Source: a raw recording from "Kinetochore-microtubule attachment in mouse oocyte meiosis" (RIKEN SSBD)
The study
The authors ask how the stability of kinetochore-microtubule attachments is controlled over time and space during meiosis I in mouse oocytes, looking at Aurora B/C kinase, the phosphatase PP2A-B56, BubR1, Cdk1 and stretching of the bivalents (paired homologous chromosomes).

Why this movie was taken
It is one of a set of oocytes expressing 3mEGFP-PP2A-B56ε (by the folder name), filmed with or without monastrol, a kinesin-5 inhibitor that disturbs bipolar spindle formation. Which condition this oocyte had is not recorded. Left: fluorescence, a maximum projection of 25 confocal planes 1 µm apart, so depth is lost. Green is the fusion; magenta is not named and marks chromosomes or kinetochores. Right: transmitted light, middle plane only. 0.068 µm per pixel, 30 µm field. 44 frames about 15.1 min apart, 0 to 647.6 min; the stage at the first frame is not recorded. Six frames are missing and black. Whole-field jumps are probably microscope re-centring. Images are smoothed, gamma 0.8, with fixed contrast per channel; bleaching is uncorrected, and a weak channel can show mostly background.

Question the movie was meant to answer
Where is PP2A-B56ε relative to the magenta-marked structures, and does its amount there change with time, with or without monastrol?

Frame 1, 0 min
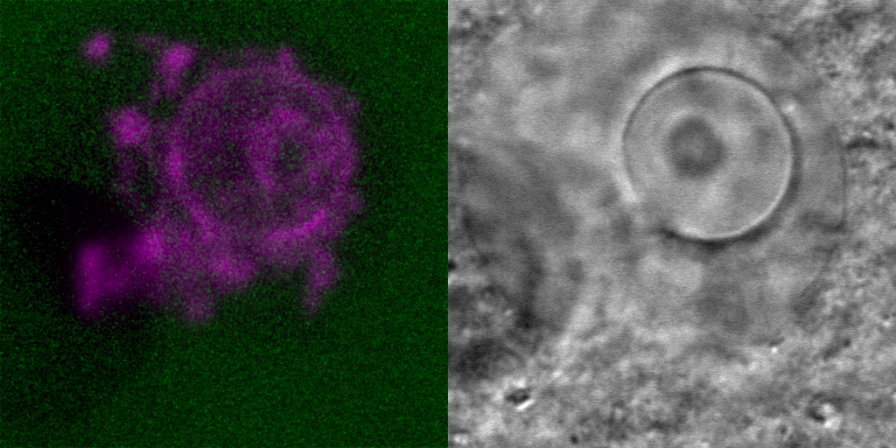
This is a fully grown mouse oocyte still arrested in prophase I, with its germinal vesicle intact. The smooth sphere in transmitted light, about 11–12 µm across with a darker core, is probably the large nucleolus rather than the whole nucleus: a fainter boundary lies outside it, and granular cytoplasm begins beyond. The magenta signal forms a shell around this sphere, with patches over it and clumps beyond it, so it most likely marks chromatin, much of it wrapped around the nucleolus as known for oocytes competent to mature. Beside the nucleus a rounded body excludes the fusion protein, so it is not cytoplasm; it could be a vacuole or an oil droplet left by injection. The blurred mass over its edge is probably out-of-focus chromatin.

On resuming meiosis, Cdk1 activation normally breaks down the nuclear envelope, the chromosomes condense into 20 bivalents, and microtubules build a spindle without centrosomes. Aurora B/C destabilises kinetochore-microtubule attachments by phosphorylation; PP2A-B56, recruited partly through BubR1, opposes it. The movie tests when B56ε reaches kinetochores, and monastrol could show whether bipolar stretching matters.

For now, PP2A-B56ε gives only weak, diffuse signal, about half as strong over the nucleus as over the cytoplasm, which suggests it is mainly cytoplasmic. No kinetochore foci are visible, and no spindle is present to attach to.

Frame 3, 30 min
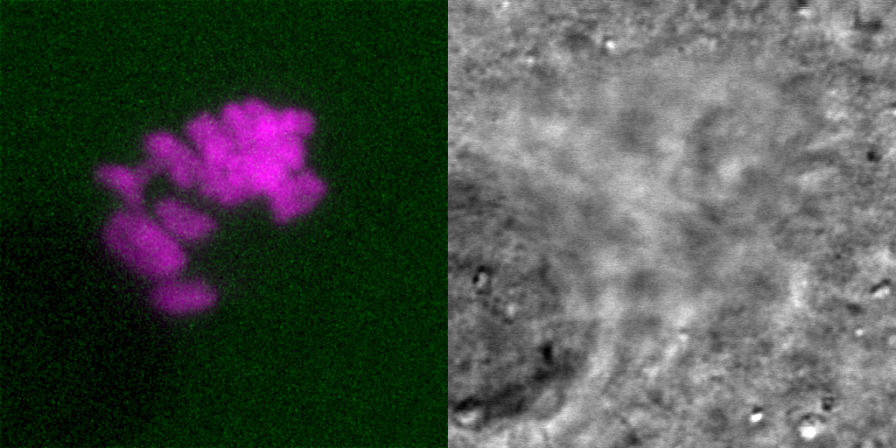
The oocyte has resumed meiosis. Within the first 15 min the germinal vesicle broke down: the nucleolus and nuclear outline are gone, and the clear area left among the granular cytoplasm is probably nucleoplasm and organelle-poor cytoplasm. Rising Cdk1 activity normally drives this by disassembling the lamina, pores and nucleolus while activating condensin.

The chromatin collapsed quickly from its shell into a lumpy mass with thin bridges, its signal brightening as the same DNA packed into less volume. By 30 min it has resolved more slowly into smooth, rod-like or oval bodies, most likely condensing bivalents. This confirms that the magenta marker labels chromatin. Several lie apart and the rest overlap in projection, with no plate or axis to suggest a bipolar spindle, as expected this early with or without monastrol.

PP2A-B56ε has flooded the former nucleus: its signal there, about half the cytoplasmic level before breakdown, matches the surroundings by 15 min, so the fusion can now reach the chromosomes. It stays weak and diffuse, without distinct kinetochore foci. Loss of the nuclear barrier has therefore not been enough for visible recruitment, though a small amount could be hidden in the background.

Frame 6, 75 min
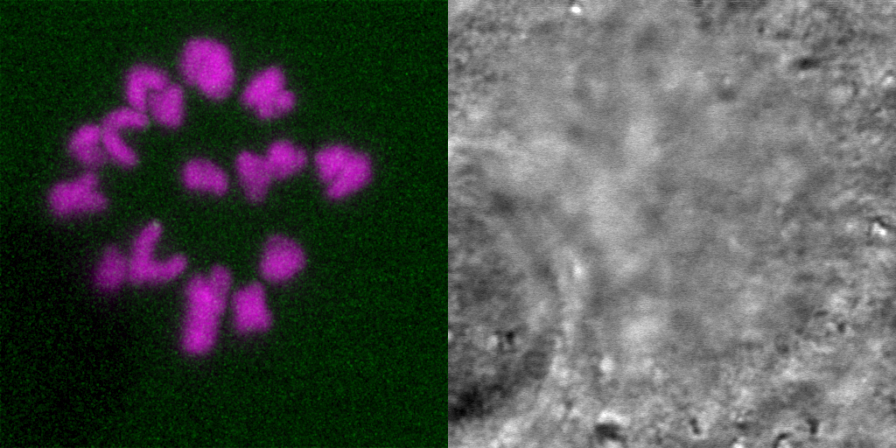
The bivalents have individualised and spread outward, probably as microtubules assemble among them. By 45 min the clump had opened into a curved chain with an empty centre. By 75 min mostly separate bodies surround a space, spanning about 21 µm compared with about 15 µm at 30 min. Their V, C and cross shapes fit homologues held together by chiasmata. Their dimmer signal may reflect less overlap in projection, though bleaching could contribute.

In other mouse oocytes, bivalents move to the surface of an early microtubule ball before forming a belt around the spindle. A similar shell is likely here, with the central bodies perhaps above or below the middle, but microtubules are not labelled. The absence of a plate or axis does not yet distinguish monastrol from control.

PP2A-B56ε remains diffuse. One faint spot at the tip of a V-shaped bivalent, where a telocentric mouse kinetochore would lie, might be early recruitment, but a single spot in one frame is not enough to say.

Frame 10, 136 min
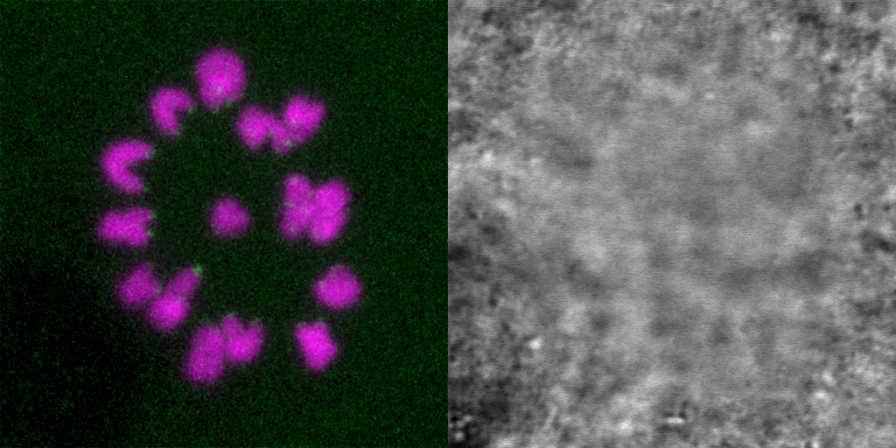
PP2A-B56ε is now visibly accumulating at kinetochores. The faint spot at one arm tip of the V-shaped bivalent persists at 105 min and is clearer by 120 and 136 min, so the tentative sighting at 75 min was probably real recruitment. By 136 min several other bivalents carry weak foci at their tips, where telocentric kinetochores should lie, while the cytoplasmic signal stays low. Local binding therefore explains this better than a general rise in the fusion protein. In other work, Cdk1 and Plk1 phosphorylate BubR1, which then binds B56; rising Cdk1 activity could be driving this here.

The bivalents have cleared into a ring around a mostly empty centre, with one body still projected there. Several C- or V-shaped bivalents turn both tips inward, so both homologues' kinetochores probably face the unlabelled microtubules. A monastrol monopole would produce this, but so would a prometaphase belt seen along the spindle axis. Neither biorientation nor stretching is evident, so this early recruitment probably does not require them.

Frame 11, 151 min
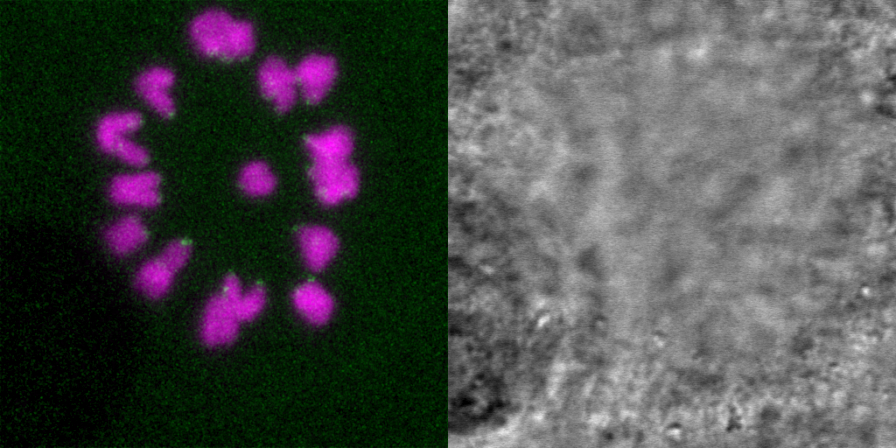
PP2A-B56ε recruitment is continuing, with foci now readable on more bivalents. They still sit at the inner ends of the chromosomes. The lower-left bivalent has the strongest signal, now a short double dot at its arm tip, possibly the two sister kinetochores. Both tips of the forked bivalent at the bottom carry foci, and its two right-hand neighbours show foci at or just beyond their inward edges. The outer faces stay bare, so the phosphatase is marking kinetochores rather than coating chromatin. The cytoplasmic signal remains low.

The ring of bivalents has hardly changed, still about 17 by 23 µm around a mostly empty centre. Some inner ends look narrow or pointed, so microtubules inside the ring may be tugging on kinetochores, although chromosome tilt could look the same. Both homologues' ends still face inward in several bivalents, with no visible stretching between opposite poles. PP2A-B56ε is therefore probably loading before bipolar tension. Monastrol and a normal prometaphase belt both remain possible.

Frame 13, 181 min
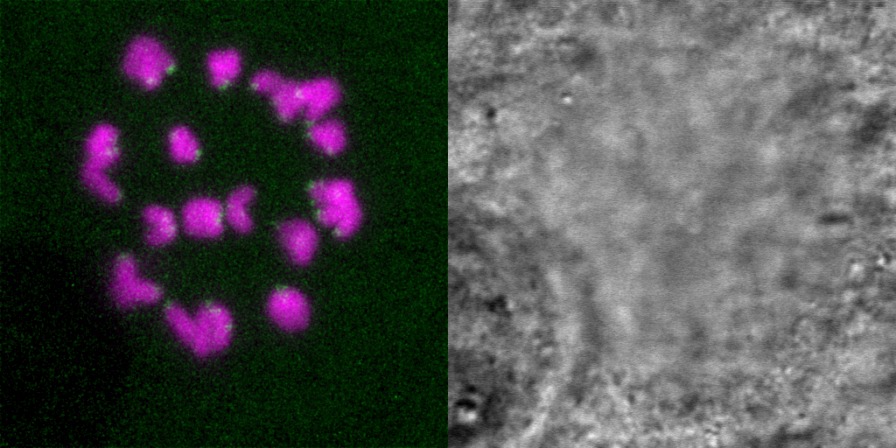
The bivalents have rearranged without congressing, and their kinetochores still point to a common interior. By 181 min the ring has opened into a broader scatter, with several bivalents now projecting across its centre, including a row of three, while the overall spread remains about 19 by 22 µm. That row is probably not a metaphase plate, because most bivalents stay outside it. Tilting of a simple belt should flatten its outline, so the scatter fits better with bivalents on a shell around microtubules.

PP2A-B56ε foci are readable on more bivalents and, though still weak, are about 40% brighter than at 151 min. They lie along the inner edges of the peripheral chromosomes, and two of the central bodies carry them on the side facing the middle right. No bivalent clearly has foci at opposite, stretched ends. This shared orientation leans toward a monopolar array, as monastrol would produce, but slow prometaphase remains possible. Phosphatase recruitment is still rising without visible bipolar stretching.

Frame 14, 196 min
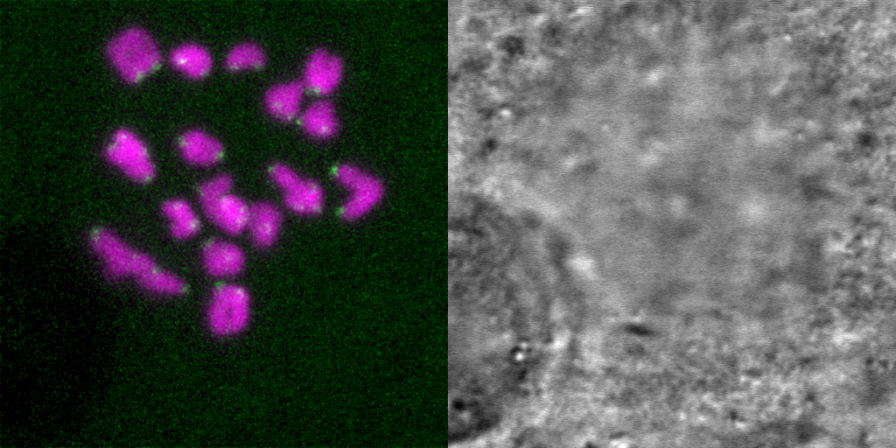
Some bivalents may be starting to biorient, although the set as a whole has not congressed. At 181 min almost all visible PP2A-B56ε faced inward. Now a small oval bivalent near the upper middle carries foci at opposite ends, and its left neighbour and a tapered bivalent right of centre probably do too. Their long axes are roughly parallel, as two emerging poles could produce. This weakens my earlier lean toward a monopole.

The case is not settled. The V-shaped bivalent at the right edge still turns both arm tips, with some of the strongest foci, toward the interior. The long body at lower left, about 7.5 µm, has signal at both ends but also near its middle, so it could be two bivalents end to end rather than one stretched. A few bivalents have gathered near the centre, but the overall spread is still about 20 by 20 µm.

PP2A-B56ε foci remain uneven but are still gaining strength, by about 15% since 181 min, while the cytoplasmic level holds steady. Loading is therefore continuing on inward-facing kinetochores as well as on those that may be biorienting.

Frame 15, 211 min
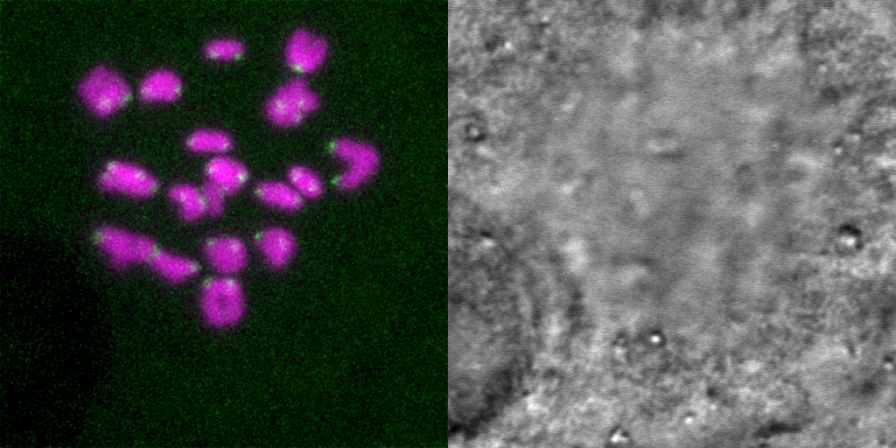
More bivalents now look as if they are turning towards biorientation, still without congression. The small oval near the upper middle has become slimmer, and PP2A-B56ε sits at or near both ends of it and of several neighbours, including the larger bivalent to its left and two ovals right of centre. Their long axes share a rough direction, suggesting that microtubule forces are gaining a common axis. This favours slow bipolarisation over a stable monopole, although a flattened or partly inhibited array remains possible.

The long lower-left body now shows a clear constriction with a focus at the junction, so it was probably two bivalents end to end, not one stretched. The tapered body right of centre may likewise have been an overlapping pair.

Peripheral bivalents lag: the V-shaped one still points both arm tips inward, and the top and bottom ones carry paired foci on their inner faces. The set still spans about 20 by 20 µm. PP2A-B56ε stays at kinetochores and keeps accumulating, its foci about 20% brighter than at 196 min, so reorientation accompanies a continuing gradual rise rather than a loss or a sudden surge.

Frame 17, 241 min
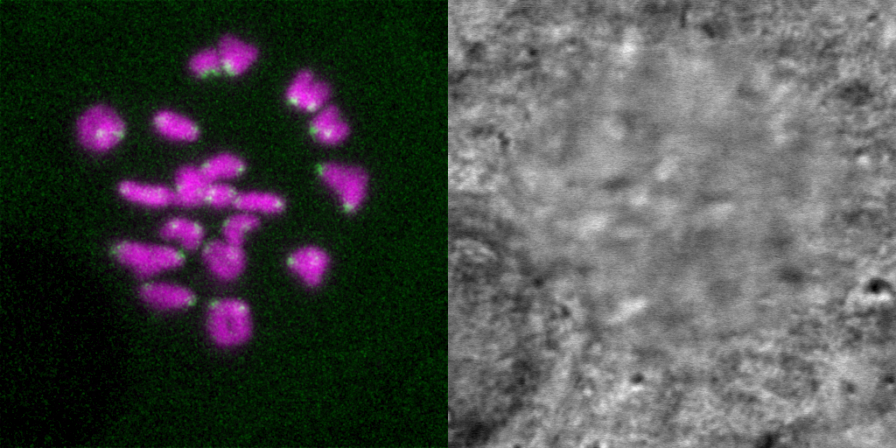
A group of central and lower-left bivalents is settling onto a shared axis, but the chromosomes are still not congressing. The long lower-left body has come apart into two bivalents, confirming the end-to-end reading; each lies roughly parallel to the other with PP2A-B56ε at or near both ends, as biorientation would produce. Several central bivalents have slimmed and now form an end-to-end row along that same direction. This is not a metaphase plate, where bivalents would lie side by side across the spindle axis. Microtubules are probably becoming aligned before forces that centre chromosomes prevail.

The V-shaped bivalent has opened, its foci moving from about 2.4 to 3.1 µm apart, perhaps through pulling, though rotation could contribute. The top and bottom bivalents still face inward, and the overall spread remains about 20 by 21 µm. A weak bipolar or flattened array fits best; neither slow prometaphase nor monastrol is excluded.

PP2A-B56ε is present on both inward-facing and apparently bioriented kinetochores, and its foci have brightened by about another 20% since 211 min. Accumulation is therefore not confined to stretched bivalents.

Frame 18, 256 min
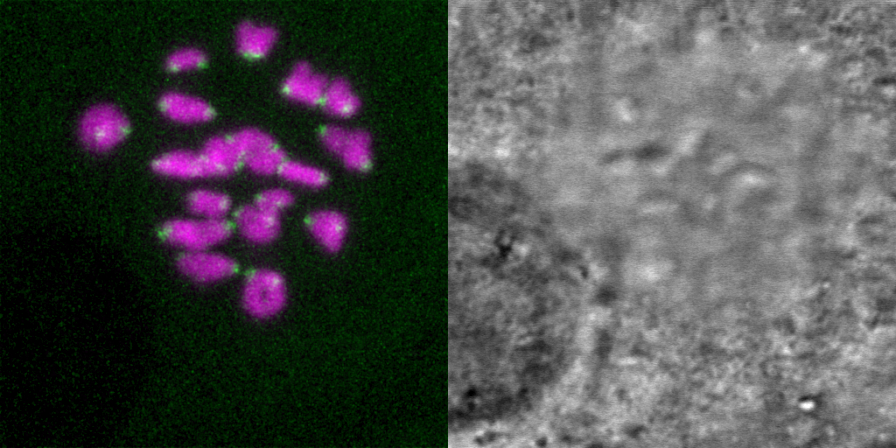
Biorientation is spreading to the outer bivalents, probably as pole-directed microtubules capture their second homologue, but congression still lags. The left member of the top pair, which faced inward at 241 min, has separated from its neighbour and carries PP2A-B56ε foci at opposite ends. The V-shaped bivalent has turned closer to the shared axis, with its foci about 3.8 µm apart, up from 3.1; the upper-left oval also looks longer between its foci. Modest pulling fits, though tilting could contribute.

The remaining top bivalent and the ring-shaped bottom one still hold their foci on the inner face. The central row has bent into an arch without forming a plate, and the set still spans about 20 by 20 µm. Weak or incomplete bipolarity remains the best fit, with condition unresolved.

PP2A-B56ε foci stand out more, several just beyond the chromatin tips. They are about 10% brighter than at 241 min, continuing the steady climb visible since 75 min. Kinetochores turning into profile may exaggerate it, but foci still seen on inner faces are bright too, so recruitment is the simpler reading. There is no sign of phosphatase loss as these bivalents reorient.

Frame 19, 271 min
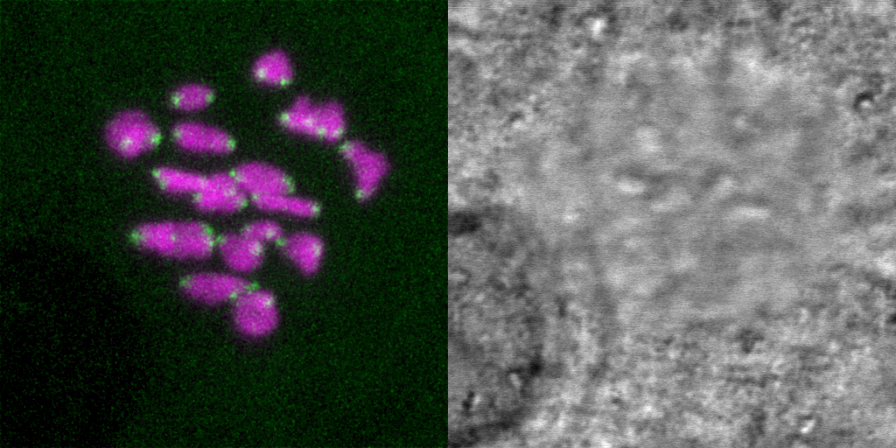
The bioriented bivalents are probably coming under more tension, but they still do not form a plate. The central arch has resolved into overlapping, roughly parallel bivalents, most with PP2A-B56ε at opposite ends. The foci on the oval bivalent above them have separated from about 3.3 to 3.8 µm, and those on its small neighbour from about 1.8 to 2.3 µm. Opposing microtubule pulls would explain this, although bivalents tilting flat could contribute. The lower bivalent that showed one clear focus now shows both.

Outer attachments remain unsettled. The former V-shaped bivalent has swung away from the shared axis and its foci have come closer, to about 3.3 µm, so the turn I read at 256 min was not stable biorientation. The top bivalent's foci have spread into two but still face inward. The set spans about 19 by 20 µm, still consistent with weak or partial bipolarity.

PP2A-B56ε is about 10% brighter at the foci than at 256 min, on elongated and inward-facing bivalents alike, so modest stretching, if real, does not remove it. A weaker signal has also begun to spread over the chromatin between the foci, above the level in the cytoplasm. This could be phosphatase on pericentromeres or along the chromosomes.

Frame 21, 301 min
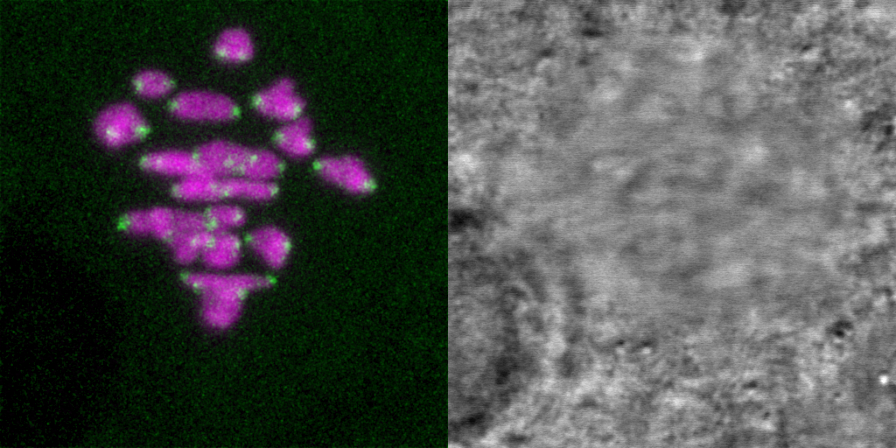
Bipolar pulling is now dominating, and the first signs of a metaphase plate are appearing. The central arch has reorganised into roughly parallel, overlapping bivalents stacked side by side across the shared axis, as a plate requires. It is still loose: several outer bivalents remain off to the sides and the set spans about 19 by 20 µm. A stable monopole is now unlikely, though slow or partly inhibited bipolarisation is not excluded.

Stretch is growing. The foci on the upper oval bivalent have moved from about 3.8 to 4.2 µm apart, and a slender lower bivalent now reaches about 6 µm between its outermost foci. The former V-shaped bivalent has swung back toward the axis, with foci at opposite ends about 3.9 µm apart.

I probably read inward-facing foci too strictly: the bottom bivalent's foci are separated along the axis while its body hangs outward, which could also be biorientation at the spindle surface.

PP2A-B56ε remains clear at the tips of stretched bivalents, so tension has not visibly displaced it.

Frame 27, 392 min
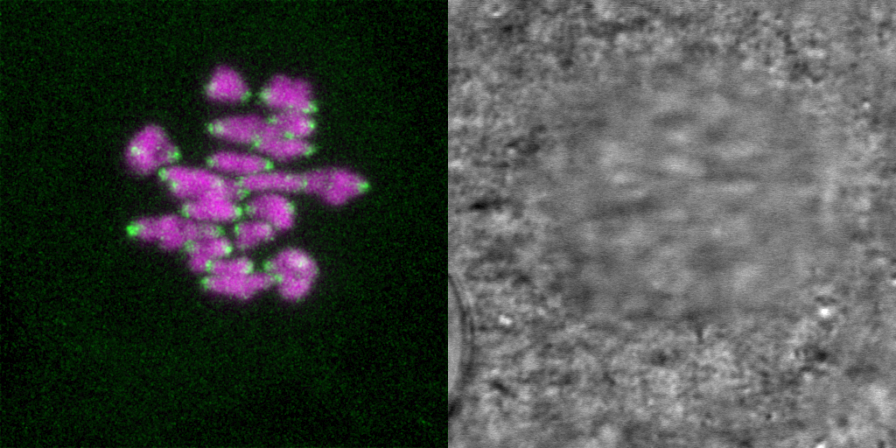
Centring forces are gaining ground: the bivalents are drawing together around a loose metaphase plate, while biorientation mostly holds. Central bivalents spread into a fairly regular side-by-side ladder by 346–361 min, then the upper ones moved closer. The former V-shaped bivalent, toward one pole, first lost ground: it parted from its neighbours between 331 and 346 min and stayed about 10 µm from the centre of the set until 377 min, then moved in to join the central group by 392 min. The set has shrunk from about 19 by 20 to 16 by 16 µm.

The plate remains staggered, with the rounded left-hand bivalent still off toward the opposite pole. Alignment is gradual, with excursions, which does not separate monastrol from control. Streaks parallel to the bivalents in the organelle-poor area are probably spindle fibres.

Stretch grows only slowly: the upper oval went from about 4.1 to 4.6 µm by 361 min, and the longest lower-left bivalent fluctuates around 5–6 µm. PP2A-B56ε foci brightened a little more, by roughly 10%, and levelled off from about 346 min. The weaker signal on the chromatin between them about doubled, building a second, broader pool. Sustained pulling has therefore not displaced the phosphatase. No homologues have separated.

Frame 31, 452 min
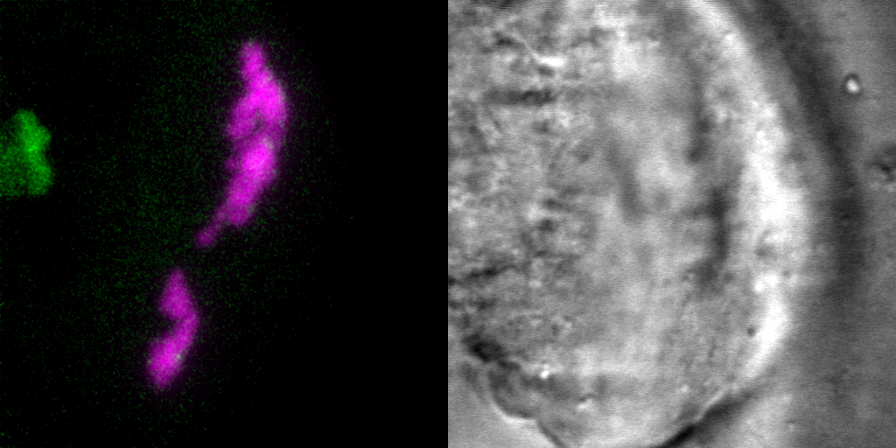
The oocyte has entered anaphase I. At 407 min the bivalents were still packing into a tighter ladder with PP2A-B56ε at opposite ends. By 422 min there are visibly more, smaller bodies than the paired homologues seen before, many with a focus at only one end. The outer ones mostly lead with that end toward the nearer pole, as expected if separase has cut arm cohesin and homologues are being pulled apart. PP2A-B56ε foci were only about 10% dimmer then, so the phosphatase was still at kinetochores when separation probably began.

By 452 min the chromatin has compacted into two unequal, elongated masses lying end to end near the cell margin, with distinct PP2A-B56ε foci gone. Falling Cdk1 activity could release the phosphatase, but dense packing or a different depth might hide it. A bright PP2A-B56ε patch without chromatin has appeared about 10 µm away, on the side toward the oocyte interior. That is where the central spindle should lie behind a set moving to the cortex, and PP2A-B56 is known at the anaphase central spindle in other cells (PMC7108865), so relocation to the midzone is the likeliest reading. The two masses are then probably parts of one set, split along the cortex, with its partner out of view. The field has jumped, so I cannot trace individual chromosomes, and polar body extrusion is not established.

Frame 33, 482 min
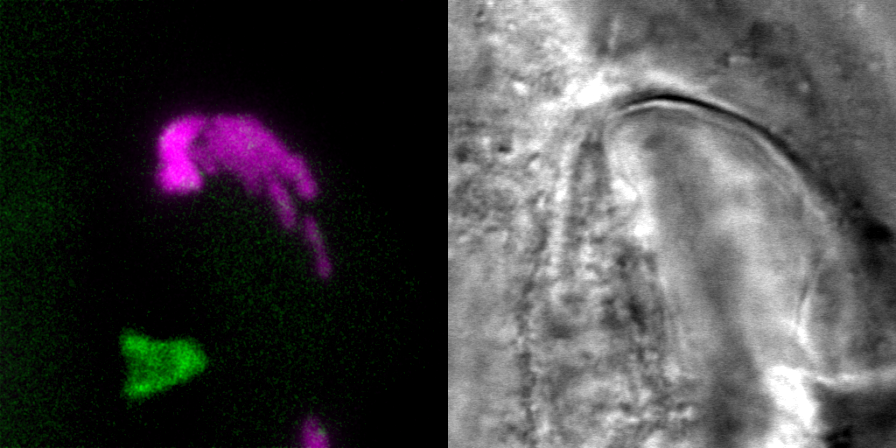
The oocyte now looks to be in late anaphase I and reshaping its cortex, probably to extrude a polar body. By 482 min a smooth, organelle-poor dome bulges beside the granular cytoplasm, with a notch where they meet. Chromatin lines the inside of the dome in a loose arc with trailing pieces, and at 467 min separate pieces were strung further along the same cortex. This set is therefore neither compact nor well gathered at a pole. The notch could be furrow ingression, but no completed cut is visible.

The PP2A-B56ε patch has a bright rim and changes from a blunt U to a wedge pointing toward the dome, on the concave side of the chromatin arc, as a central spindle squeezed by a furrow might. In human cells, KIF4A acts with PP2A-B56 at the anaphase central spindle (PMC7108865), so B56ε may have moved there from kinetochores, where distinct foci remain absent. The partner set should lie on the other side of the patch and is out of view. An unrelated aggregate is not excluded, and the monastrol condition remains unresolved.

